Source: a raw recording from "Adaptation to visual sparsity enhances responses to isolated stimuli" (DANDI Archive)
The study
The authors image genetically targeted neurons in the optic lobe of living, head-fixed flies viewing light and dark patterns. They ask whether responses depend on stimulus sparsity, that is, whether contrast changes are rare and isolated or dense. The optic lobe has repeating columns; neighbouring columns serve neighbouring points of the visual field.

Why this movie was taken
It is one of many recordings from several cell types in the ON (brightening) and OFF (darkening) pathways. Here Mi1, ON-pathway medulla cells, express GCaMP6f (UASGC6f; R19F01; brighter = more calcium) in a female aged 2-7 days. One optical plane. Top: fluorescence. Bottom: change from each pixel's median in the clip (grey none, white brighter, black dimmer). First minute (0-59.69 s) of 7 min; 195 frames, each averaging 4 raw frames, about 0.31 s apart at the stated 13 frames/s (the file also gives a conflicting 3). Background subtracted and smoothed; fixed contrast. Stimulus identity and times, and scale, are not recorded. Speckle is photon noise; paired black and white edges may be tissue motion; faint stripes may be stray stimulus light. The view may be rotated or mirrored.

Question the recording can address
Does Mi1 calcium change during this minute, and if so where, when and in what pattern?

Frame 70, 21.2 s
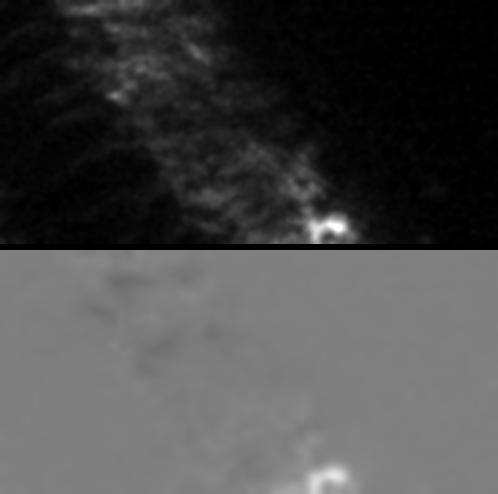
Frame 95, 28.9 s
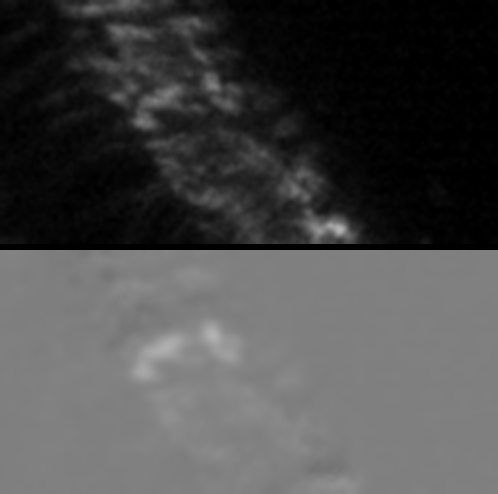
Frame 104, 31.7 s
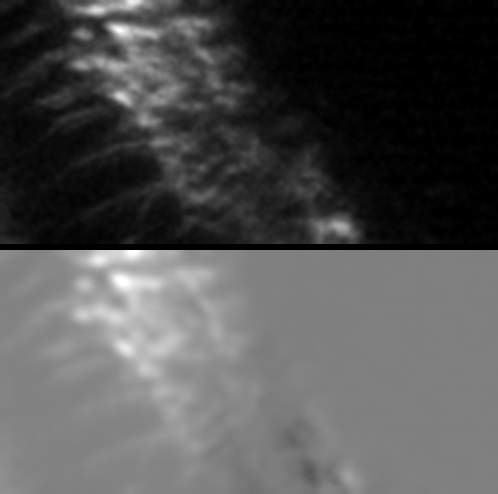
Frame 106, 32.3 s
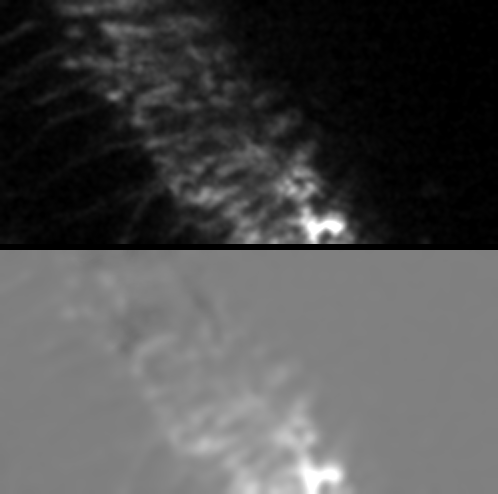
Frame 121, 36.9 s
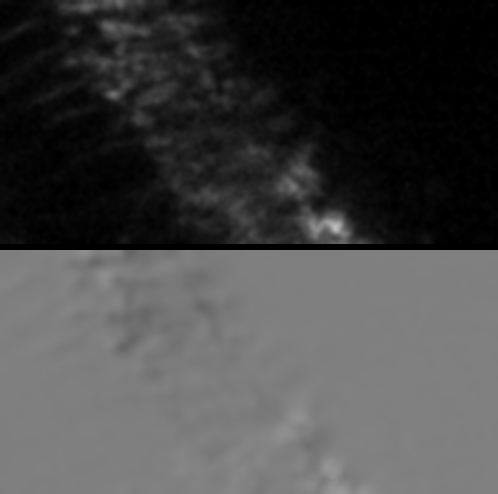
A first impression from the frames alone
The locally active group of Mi1 columns drifts slowly across the map over about 45 s, against a background of fast alternating sweeps. Seen: between sweeps the most raised columns form a strip across the band. It lies in the far half at 15-20 s (with a second raised region at the neurite-rich end), just beyond the middle at 23-25 s, at the middle at 28-35 s, between the middle and the neurite-rich end at 47-55 s, and at the neurite-rich end at 57.8 s. The group at 40.9 s is broader and partly out of order. Nearly the same loop phase (28.9 and 53.5 s) gives a strip in different columns, nearer the neurite-rich end the second time. The notes treat these as separate local responses. Inference: one persistent contrast may be shifting across the columns, either because it moves slowly on the screen or because the retina or gaze drifts under a static edge. Drosophila retinas are known to be moved by muscles. A drift of excitability within the medulla is a third possibility. The recurring sweep times set a limit on gaze drift, because a shift should delay one sweep direction and advance the other, and no such split is obvious at this frame interval.

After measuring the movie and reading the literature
Active columns hold still rather than drift slowly
Between fast waves of activity in one fly's visual brain, four column-shaped patches of Mi1 activity came up one after another and mostly stayed in place for seconds, so what looked like a slow drift is better described as a few stationary patches taking turns; what switches them is unknown.

What could not be tested comes first. Without the stimulus log, unaveraged frames, the remaining six minutes or eye position, the cause of this activity is unknown. The one gaze test available, whether opposite sweeps shift in time with opposite sign, showed no trend but has scatter near half the predicted effect.

Mi1 cells are columnar, so a strip that stays bright between sweeps marks local activity at one point of the map. The reader saw such strips and inferred one group drifting slowly. The strips and their order after 23 s are real: bins 19, 14, 9, 5. Smooth drift is not supported. In 5 of 7 gaps after 20 s the strongest place is the same in both halves. Footprints repeat across sweeps (r 0.75-0.88 and 0.40-0.93) and differ between the bin-14 and bin-9 columns (-0.42 to 0.30). Over 72 frames in 7 dwell windows, fixed positions explain more (R2 0.657) than a straight drift (0.566); the test chose correctly in 10 of 10 injected drifts and 10 of 10 injected steps. The group at 40.9 s is the bin-9 column, not out of order.

Two facts weigh against a single moving source. The bin-9 region was raised at 17-23 s, before bins 19 and 14, and secondary spots do not shift in parallel.

Some results go against my reading. The sequence is ordered. Only 1 of 4 columns came on abruptly (bin 14, at 27.7 s); the others rose over 1-2 s. Some dwells contain small movement, mostly opposite to the drift. The early bin-9 patch is broad and at 21-23 s is not the strongest. A source moving in steps remains possible.

In 4 other flies with usable maps I saw no clear ordered march, though stationary local activity occurs in each; it is not the rule there (4 of 7, 1 of 5, 2 of 5, 2 of 5 gaps). Its timing is partly shared between flies with matching sweeps, strongly in two Tm1 flies and weakly in Mi1, so part is probably evoked by unlogged stimuli.

Averaging and projection cannot create dwells of seconds, and strip positions survive three projection angles, but they hide fast steps and may merge neighbours. A one-minute excerpt may make chance look like a trend.

PMC10103069, the nearest paper opened, shows retinas that hold and then jump; it makes stepwise gaze the best remaining form of the reader's idea. What is left as new is an unexplained sequence in one fly. The source paper was not available; its record does not mention it.

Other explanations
1. Stepwise gaze change under a static contrast, about 15%. For: ordered hops between held positions; PMC10103069 (opened) reports that retinas hold and then jump. Against: secondary spots do not shift in parallel. The sweep-timing test did not support it but cannot decide: reverse sweep minus midpoint of flanking forward sweeps is -0.54, -0.32, -0.54, -0.44 s (my arithmetic), scatter about 0.1 s against a predicted change of about 0.26 s. Eye position untested.
2. A contrast moving on the screen, smoothly or in steps, about 7%. Smooth motion is disfavoured by; stepped motion is not. rec_16123823, with nearly the same sweep times, held bin 27 at about 11-32 s, but its visual field coverage is unknown.
3. A slow wave of medulla excitability, about 3%. Against: dwells; bin 9 raised early.
4. Tissue motion, focus, averaging or display, about 5%. Column residuals correlate with image shift at r -0.30 to 0.05, and strip positions agree within 1-2 bins for three projection tilts. Axial motion was not tested. Four-frame averaging (0.31 s) cannot create dwells of seconds but hides fast movement within a step. Projection can merge neighbouring columns, so single-cell identity is inferred. The 1 min excerpt could make a chance sequence look like a trend.

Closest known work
Nearest opened paper: PMC10103069 (passages). Drosophila retinal muscles shift receptive fields; a tethered flying fly holds its retina at one position and then moves it rapidly to another; in darkness it drifts. Same: a possible source of ordered hops. Different: pseudopupil tracking and recordings from LC14 and lobula plate cells, with no Mi1 imaging in the passages read. Left as new: only an unexplained sequence of four Mi1 patches in one fly, not a demonstrated phenomenon.
PMC5737883 (opened, passages): states that Mi1 and Tm3 keep a DC component of about 10-20% of the transient peak. Same: permits sustained local responses to static light. Different: no map of separate columns over time.
PMC12672718 (abstract only): model of sustained to transient dynamics in fly optic lobe cells.
PMC8371135 (abstract only): contrast-opponent responses in OFF-pathway inputs.

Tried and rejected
Straight drift: disfavoured against fixed positions, with synthetic drift and step controls, footprints and half-gap stability, 5 of 7. In-plane tissue motion: weak correlation. Projection angle: strip positions agree within 1-2 bins at tilts 0.2, 0.35 and 0.5. Gaze from opposite sweeps: undecided. Shared stimulus drift: not seen in rec_16123823. Claim narrowed: that the columns switch on abruptly holds for 1 of 4. Rank correlation of top peak with time (main -0.77, rec_16123823 -0.53, rec_16123932 +0.45, rec_16123772 +0.37) is not used as a drift test because dwells make points non-independent.

